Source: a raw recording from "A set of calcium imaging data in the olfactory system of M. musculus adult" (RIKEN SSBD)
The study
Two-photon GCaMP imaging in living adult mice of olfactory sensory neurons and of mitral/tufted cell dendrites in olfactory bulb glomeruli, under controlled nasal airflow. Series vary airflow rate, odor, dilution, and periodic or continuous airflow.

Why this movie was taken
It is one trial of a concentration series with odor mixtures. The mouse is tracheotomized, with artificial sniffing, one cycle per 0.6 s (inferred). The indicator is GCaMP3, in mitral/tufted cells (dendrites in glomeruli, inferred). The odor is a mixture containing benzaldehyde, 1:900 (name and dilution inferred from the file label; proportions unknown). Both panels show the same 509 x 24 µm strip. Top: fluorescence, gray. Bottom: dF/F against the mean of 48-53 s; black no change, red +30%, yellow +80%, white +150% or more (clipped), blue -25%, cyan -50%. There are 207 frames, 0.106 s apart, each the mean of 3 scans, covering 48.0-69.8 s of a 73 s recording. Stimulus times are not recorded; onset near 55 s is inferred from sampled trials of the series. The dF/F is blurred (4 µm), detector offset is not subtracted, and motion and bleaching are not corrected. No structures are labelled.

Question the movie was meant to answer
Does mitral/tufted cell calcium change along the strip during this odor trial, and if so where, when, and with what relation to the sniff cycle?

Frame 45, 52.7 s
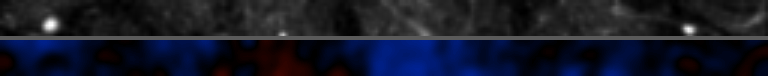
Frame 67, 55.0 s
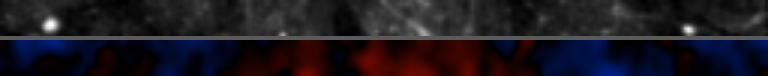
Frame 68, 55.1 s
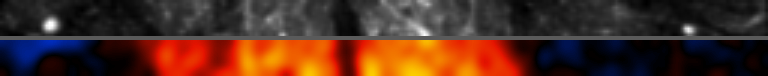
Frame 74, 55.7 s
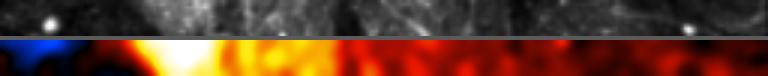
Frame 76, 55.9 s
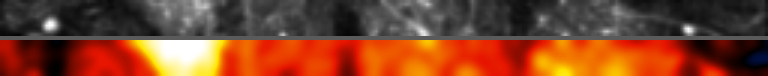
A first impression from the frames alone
Sniff-rate pulse size stays roughly constant while the tonic calcium level beneath it rises and falls several-fold. Seen, from values measured in the notes: mid-strip crest-to-trough swings are about 25% of baseline fluorescence at 58-61.5 s (about 95 to 70%), about 24-26% at 63-64 s (59 to 35%, 56 to 30%), about 22% at 64.6-64.9 s and about 17% at 68.5-68.7 s. The larger pre-odor swings were of similar order, about 10-20%. The cycle mean meanwhile goes from near zero to about 80% and back to about 20%. The notes describe pulses on a raised level but not that the two parts are nearly independent. Inference: an airflow-driven phasic input may add to a separate tonic odor drive, instead of odor multiplying the sniff response. Tonic drive could come from odor retained in mucus, or from recurrent external tufted cell excitation. Slow indicator decay alone is a weak explanation for the pedestal, because the same tufts fell from about 73% to 22% in roughly 0.4 s at onset. GCaMP3 nonlinearity could still compress or expand the swings.

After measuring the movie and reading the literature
Sniff pulses grow while odor raises calcium
In the middle of this strip of mouse olfactory bulb, the small calcium pulse at each artificial sniff did not keep one size while odor raised the average calcium level: in both trials examined it roughly doubled and peaked about 0.1 s later, then returned toward its earlier size and timing.

The test that would decide this, periodic against continuous airflow with calibrated calcium, could not be run. What follows concerns one mid-strip region in two trials of the same strip; mechanism is untested.

Mitral/tufted tufts there pulse with each artificial sniff before odor is inferred to arrive. The first reader proposed that these pulses keep their size while odor raises and lowers the level beneath them, so that airflow simply adds to a tonic odor drive. The quoted swings are close to correct: 0.25 of baseline at 58-61.5 s, 0.25 at 63-65 s and 0.17 at 67-69.8 s. The generalisation is not. Pre-odor pulses average 0.12, and 4 of 4 odor windows exceed 5 of 5 pre-odor windows in both movies (exact p 0.016 each), although the margin in the second is tiny. Across the main trial amplitude rises with mean and levels off near 0.25; a constant pulse fits worst. The flat impression comes from 57.5-65 s, where amplitude indeed does not follow the mean (n=6). Neighbouring windows are not independent, and a shift-based null gives only p 0.07.

Timing gives a second line. During the presumed odor period the pulse peaks 0.06-0.10 s late in the main movie and 0.09-0.13 s late in the other, 4 of 4 windows each, then reverts. A fixed pulse on the measured pedestal produces no such shift. The delay belongs to this region: region A is advanced in both movies and B slightly advanced in the second. Region B's pulses nearly vanish below baseline and exceed 0.5 when its mean is near 1.

Could processing have made this? Frame averaging attenuates every pulse alike, and the colour scale barely clips. Registration leaves the doubling and delay unchanged. The uncorrected detector offset makes fractional changes depend on the panel, so I do not rely on them.

Against my reading, an additive calcium pulse is not excluded. With assumed cooperativity a constant calcium pulse would grow in fluorescence, and after odor the pulse has normal timing yet stays enlarged in 6 of 6 windows, as that rival predicts. Conversely, a constant fluorescence swing would not have demonstrated addition. Slow indicator decay is a weak account of the pedestal, as the reader said; its true source is unknown.

The nearest opened work separates tonic from respiration-coupled input to these tufts; another models summed sniff pulses. The probable source, Iwata et al. 2017, was not read; a citing paper describes airflow-driven oscillation and phase coding. I judge the claim of constancy unsupported and the behaviour an ordinary case.

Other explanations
1. Constant calcium pulse plus tonic drive, seen through a supralinear indicator (the first reader's idea, rescued). For: a Hill model with assumed parameters turns a constant calcium pulse of 0.12 into 0.18-0.73 at mean 0.75 for n 2.1-2.5, and shrinks it for n 1; observed about 0.24. Post-odor windows fit it well: normal timing, enlarged pulse. Against: odor-period delay and pulse loss in B. The model has no kinetics; calcium-dependent indicator kinetics could add delay, though near a mean of 0.4 the delay is 0.065 s at 55.8 s (an onset-contaminated window) and about 0 at 63-64 s. About 22%.
2. Multiplicative gain alone: pulse a fixed fraction of fluorescence. For: AICc -101.2 with one parameter; fraction 0.12-0.17. Against: phase shift; in B the fraction goes 0.073 to 0.286; in the gray panel the mid-strip fraction falls 0.237 to 0.184, so the result depends on an unknown offset. About 12%.
3. Motion or focus: in-plane motion is excluded as the cause. Axial motion is unlikely, because B is nearly silent (0.002-0.01) at 57-62 s while mid-strip pulses. Bead-centroid wobble of 0.15-0.74 px was not seen by registration and is probably brightness bias. About 2%.
4. Slow indicator decay as the pedestal: against, fast fall at onset. About 2%.
Retained odor versus recurrent excitation as the pedestal's source: untested.

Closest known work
Nearest opened: PMC8059884 (passages), glutamate imaging on M/T tufts in mice. Same: respiration-coupled and tonic odor signals, differing by glomerulus and odor; higher concentration can raise the tonic part. Differs: glutamate sensor, free respiration for that result, no amplitude-against-mean relation in the passages read. Left as new here: only the within-trial covariation of pulse size, timing and mean in one region.
PMC3610170 (passages): sniff-triggered responses summed with a single amplitude predict anesthetized M/T signals well; there the pedestal is summed pulses.
PMC6597857 (passages): prolonged excitation after single artificial inhalations may set tonic level.
PMC12506969 (passages): cites Iwata 2017; airflow-driven oscillation and phase coding.
PMC10957668 and PMC4585128: opened, searched words not found.
Openings only: PMC6325545, PMC3027679, PMC7378796. PMC6596515 not in the collection.

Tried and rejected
Constant-amplitude model: fits worst. Pedestal leaking into phase: rejected by injection. In-plane motion: rejected by registration. Clipping and repeated frames: rejected. Restricting to 57.5-65 s reproduces the flat impression. Naive p-values for amplitude-mean correlation: replaced by a circular-shift null, which is inconclusive at 0.07. Hill calibration: depends on assumed parameters. Gray-panel fraction: display floor unknown. A general odor delay: rejected, regions A and B differ. Region B's half-cycle shift late in the main movie was seen but not pursued.

